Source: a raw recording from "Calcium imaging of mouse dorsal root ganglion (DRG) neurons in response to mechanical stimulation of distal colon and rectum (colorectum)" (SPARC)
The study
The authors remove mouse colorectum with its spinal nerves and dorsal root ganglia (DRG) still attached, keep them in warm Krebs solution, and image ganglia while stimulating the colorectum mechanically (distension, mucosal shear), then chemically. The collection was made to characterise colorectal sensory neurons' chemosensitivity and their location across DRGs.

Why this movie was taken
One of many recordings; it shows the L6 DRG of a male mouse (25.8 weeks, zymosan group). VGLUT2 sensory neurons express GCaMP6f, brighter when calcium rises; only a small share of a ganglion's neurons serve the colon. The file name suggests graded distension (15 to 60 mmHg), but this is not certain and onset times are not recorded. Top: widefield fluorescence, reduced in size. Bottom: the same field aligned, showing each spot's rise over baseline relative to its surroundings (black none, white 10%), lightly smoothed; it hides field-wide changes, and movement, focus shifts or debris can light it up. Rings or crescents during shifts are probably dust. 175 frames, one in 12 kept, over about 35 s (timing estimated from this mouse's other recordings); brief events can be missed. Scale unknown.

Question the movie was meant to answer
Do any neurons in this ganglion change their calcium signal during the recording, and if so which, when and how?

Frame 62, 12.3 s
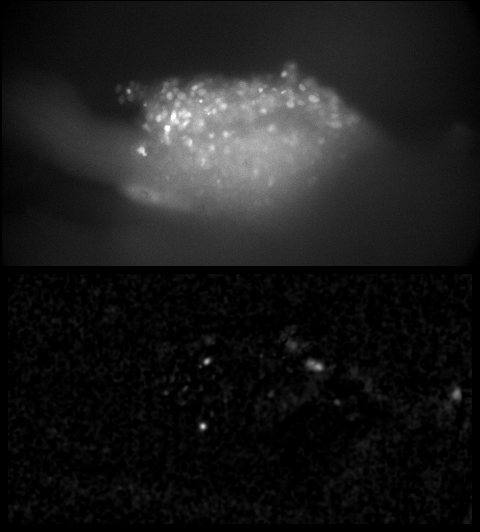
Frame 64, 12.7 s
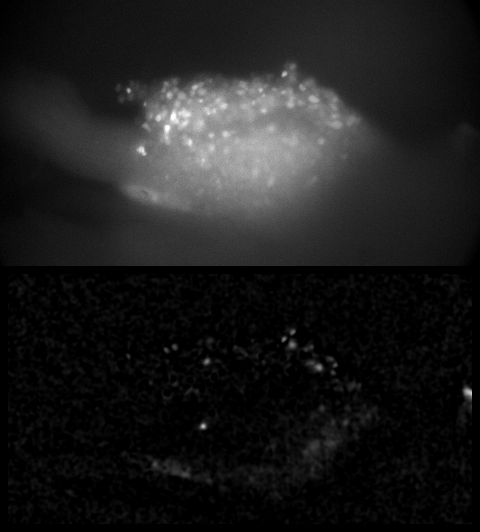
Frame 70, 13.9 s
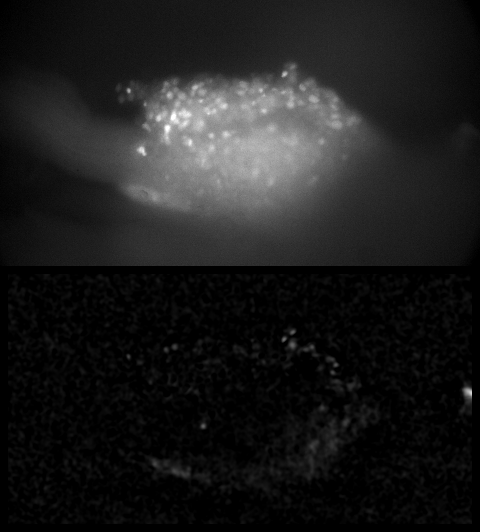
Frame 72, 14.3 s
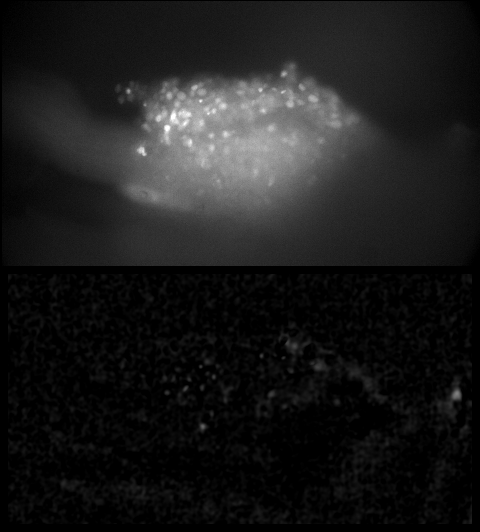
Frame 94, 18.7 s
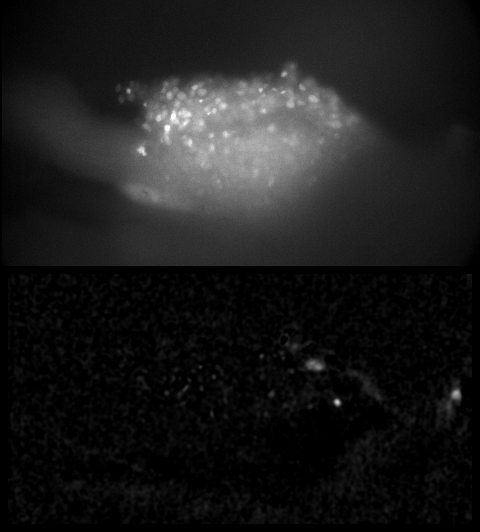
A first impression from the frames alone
The most repeatable responder seems to start weakly and late in episode one, then responds fast and fully in later episodes. The faint spot seen at 11.9 and 12.3 s, left in the notes as an unlinked candidate, lies at the same place in the aligned map as the soma that is bright at 14.9, 20.9 and 28.0 s. If it is the same cell, it begins about 3.4 s after the first shift. It is clear within about 0.7 s of the second shift and by 0.4 s after the third, and it is already rising with the fourth. Strength saturates after episode two while latency shortens. A first step just at threshold, with slow tissue creep bringing the ending to firing, would do this. So would sensitisation by the first stretch. The first-episode signal is faint and lies beside a dark displacement area, so the link is inferred from position.

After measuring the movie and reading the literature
Gut-stretch neuron answers first push weakly, twice
In two of two distension recordings of the same ganglion, one gut-sensing neuron answered the first of four stretches weakly and the next three strongly; in one of them its weak first answer was a brief flicker, about two seconds of little activity and a faint return, so the faint late spot was not its first response.

What cannot be tested comes first: there is no pressure or onset record, only one frame in 12, and no repeated identical step. Cause is therefore inferred, and the claim concerns one soma.

The faint late spot is real and belongs to the cell that is bright later. It peaks at the same pixel, and none of 400 controls, nor of 300 nearby controls under each of three alignments, including none, matches it. The display processing did not create it.

The timing claim fails. The same soma brightens at frames 40-42, about 0.4 s after the first shift, again beyond every control. It then falls back, and rises weakly from about 3 s. First crossing of a fixed small threshold is 0.4 s in all four steps, so onset latency does not shorten here. Size does change: 5.9, then 17.9, 15.3 and 14.0. The faster climbs of steps three and four are helped by calcium left from the step before.

In a second run of the ganglion, Lyr0_2d, the first step is again weak: 5.6 against 15.2, 12.9 and 11.8. Weak then strong is thus 2 of 2 runs. A lasting sensitisation by the first stretch would not predict this, but priming that wears off between runs would. The time course is not repeated: in Lyr0_2d there is no onset flicker, the response builds over one to three seconds and fades during the hold. Slow creep as the cause of the late return is therefore only one possibility, beside contraction or chance firing near threshold.

Evidence against a simple pressure ladder must be weighed. In the main run only 3 of 6 responders are weaker at step 1 than at step 2; three answer the first step and skip the second. In Lyr0_2d 5 of 6, and in another mouse 6 of 7, are weaker at step 1. Two of the step-one responders in the main run, close neighbours of this soma, flare at the same moment as its flicker. A filling or flow transient, or a contraction, peculiar to that first opening could explain all three; the soma does respond to shear (10.22, 0/300 controls). This is inference.

I keep a working-near-threshold account for this soma at about 70%. Nearest is Guo 2019, PMC6513768 (opened), which uses the same preparation, sorts cells by threshold and says that threshold stimuli evoke only a few spikes over seconds. What is left is a flicker, pause and return in one cell in one of two runs: a small detail, of low interest until a pressure-locked, full-rate recording with repeated lowest steps is made.

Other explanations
1. Sensitisation or priming by the first stretch, about 15%. For: weak then strong within each run, order and pressure are confounded. Against: step 1 is weak in 2 of 2 runs, so the effect would have to wear off between them; the interval and order of the runs are unknown. Onset is already 0.4 s in step 1 of the main run, but half-rise shortens in Lyr0_2d, which sensitisation could also give.
2. Slow tissue creep as cause of the late return, about 30% within the threshold account. For: return after 3 s of hold. Against: the first-step response fades during the hold in Lyr0_2d; wall strain not measured.
3. Contraction, background activity or chance spikes as cause of the late return, about 40% within it. For: neuron (203,160) is active out of step with the shifts. Against: the late signal falls when the tissue returns. Not testable with one case.
4. Focus or displacement artefact: about 3% for the late signal, 7% for the flicker. Against: 0/300 nearby controls under each of three alignments, and present at frames 41-42 in the held position. Axial focus overshoot confined to one soma cannot be fully excluded.
5. Overlapping soma, about 3%: same pixel, but one above another in depth cannot be separated.

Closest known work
PMC6513768 (Guo 2019; opened, parts read), nearest: same preparation, L6, 5-s graded steps; classes by threshold; Figure 3B caption describes graded responses; says colorectal afferents at threshold fire only a few spikes over seconds. Same: sparse weak activity at a barely effective step. Left as new: only the flicker-pause-return detail, seen in one cell in one of two runs.
PMC7991386 (Bian 2021; opened, parts read): same system and classes; same difference.
PMC6288476 (review; opened, excerpts): low-threshold muscular and muscular-mucosal classes, pelvic muscular afferents adapt slowly; no step latency in the excerpts.
PMC12401814, PMC9200837, PMC5298880, PMC10613129: search openings only, not opened; no match seen there.

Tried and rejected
Latency shortening in the main movie: rejected (0.4 s at every step), though half-rise shortens in Lyr0_2d. A repeated late rise: rejected (Lyr0_2d late minus early -0.11, 65/120 controls higher). Pressure ladder for all responders: rejected as a general account of the main run (3 of 6); no run showed strictly rising responses in more than 1 cell (0/6, 1/6, 1/7), mostly because of plateaus and adaptation. My earlier statement that other cells 'grow or join' was by eye; it is now counted, and three main-run cells go the other way. The cell at (281,87) sits in moving edge tissue (negative values), so its counts are weak. Onset against pre-shift frames was contaminated by displacement; replaced by comparison with the held position. The comparison windows were chosen after seeing the trace. First registration script failed.
PROCESSING: the lower panel's smoothing in time and its clipping helped hide the flicker and made the fourth onset look 'already rising'. The spots themselves appear in the unaligned upper panel, so alignment and that panel's processing did not make them. The upper panel is reduced in size and one frame in 12 is kept: events under 0.2 s are missed, latencies are good to about 0.2 s, and the flicker rests on about three frames.

